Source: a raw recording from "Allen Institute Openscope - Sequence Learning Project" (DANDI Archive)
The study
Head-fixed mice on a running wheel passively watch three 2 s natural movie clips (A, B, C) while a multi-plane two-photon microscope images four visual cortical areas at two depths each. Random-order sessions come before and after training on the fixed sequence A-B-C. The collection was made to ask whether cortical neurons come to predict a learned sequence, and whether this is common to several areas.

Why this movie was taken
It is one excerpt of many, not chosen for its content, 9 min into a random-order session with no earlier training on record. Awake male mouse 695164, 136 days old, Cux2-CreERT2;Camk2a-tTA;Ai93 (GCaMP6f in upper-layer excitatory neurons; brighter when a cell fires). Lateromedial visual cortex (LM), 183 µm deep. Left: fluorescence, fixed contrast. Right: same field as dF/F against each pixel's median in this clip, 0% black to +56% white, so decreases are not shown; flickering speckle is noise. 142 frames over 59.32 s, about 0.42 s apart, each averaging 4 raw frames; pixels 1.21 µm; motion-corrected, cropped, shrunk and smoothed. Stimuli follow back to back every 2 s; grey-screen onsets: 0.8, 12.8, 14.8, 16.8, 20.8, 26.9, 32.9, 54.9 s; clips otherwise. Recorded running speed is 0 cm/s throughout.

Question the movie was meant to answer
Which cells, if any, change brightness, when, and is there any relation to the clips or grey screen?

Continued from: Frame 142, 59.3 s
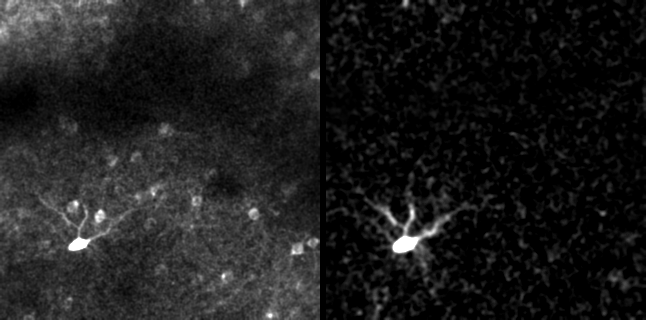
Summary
These LM upper-layer excitatory neurons fire sparsely, in brief bursts that shift from cell to cell. Spikes admit calcium, GCaMP6f brightens, and clearance usually returns the soma to baseline within about 0.4 to 1.7 s. Most steadily labelled somata show little or no activity.

The elongated neuron dominated, with strong bursts at 0.4, 5.0, 8.8, 11.4, 24.4, 31.1, 47.1, 57.2 and 59.3 s. A tissue-edge neuron burst at 4.6, 8.8, 10.9, 37.0, 45.0, 46.7, 53.0 and 54.7 s, and modestly at 42.9 s. A neuron bordering the vessel shadow fired the most extensive burst, peaking at 50.9 s, and a round neuron in the deeper-lit tissue burst at 39.5 s.

Dendrites usually dimmed before somata, as expected for thin processes. Diffuse neuropil brightened by 7 to 10% at 22.7 to 23.1, 29.0 and 36.2 s while labelled cells stayed sharp and in place, so shared activity fits better than focus shifts. The mouse never ran, so running cannot explain the firing.

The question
Yes, for several cells. The elongated neuron rose by a third or more within about 0.6 s of all seven onsets of clip C, often again late in C, and showed no clear event in grey. Outside C it fired strongly once (8.8 s, between two Bs) and weakly at 40.0 s in A. The tissue-edge neuron fired at the end of all nine B presentations and at no other time, and the edge neuron beyond the shadow at most of them. Shuffling the stimulus labels almost never gives such matches (p about 0.00002 for each). The shadow-border neuron burst late in only two of six A clips, so its tuning is unsettled.

Grey held about a third as many new rises per frame as clips, and diffuse signal was about 3% lower. Firing at 27.8 and 55.5 s shows that grey does not silence the population.

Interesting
1. The elongated neuron has two response times within clip C, near 0.3 s and 1.4 to 1.9 s. In a training session of this mouse a week later, what is probably the same neuron again rose only during C, early in seven of ten presentations. Confident of the link to C; unsure of the feature, and in training C also always follows B. Test: play C in pieces and reversed.

2. The tissue-edge neuron starts about 1.7 to 1.8 s into B, whatever follows (A, B, C or grey), before any sequence training. After A-B-C training such a cell would look as if it predicted C. Confident here. Test: compare its late-B response with and without C following, before and after training.

3. The two soma-sized signals in line with an edge neuron at 46.7 s are probably neighbours, since each rose at another time without the other. Three cells sharing late-B firing may share input. Moderately sure. Test: pairwise correlations over the whole session, with repeats of B subtracted.

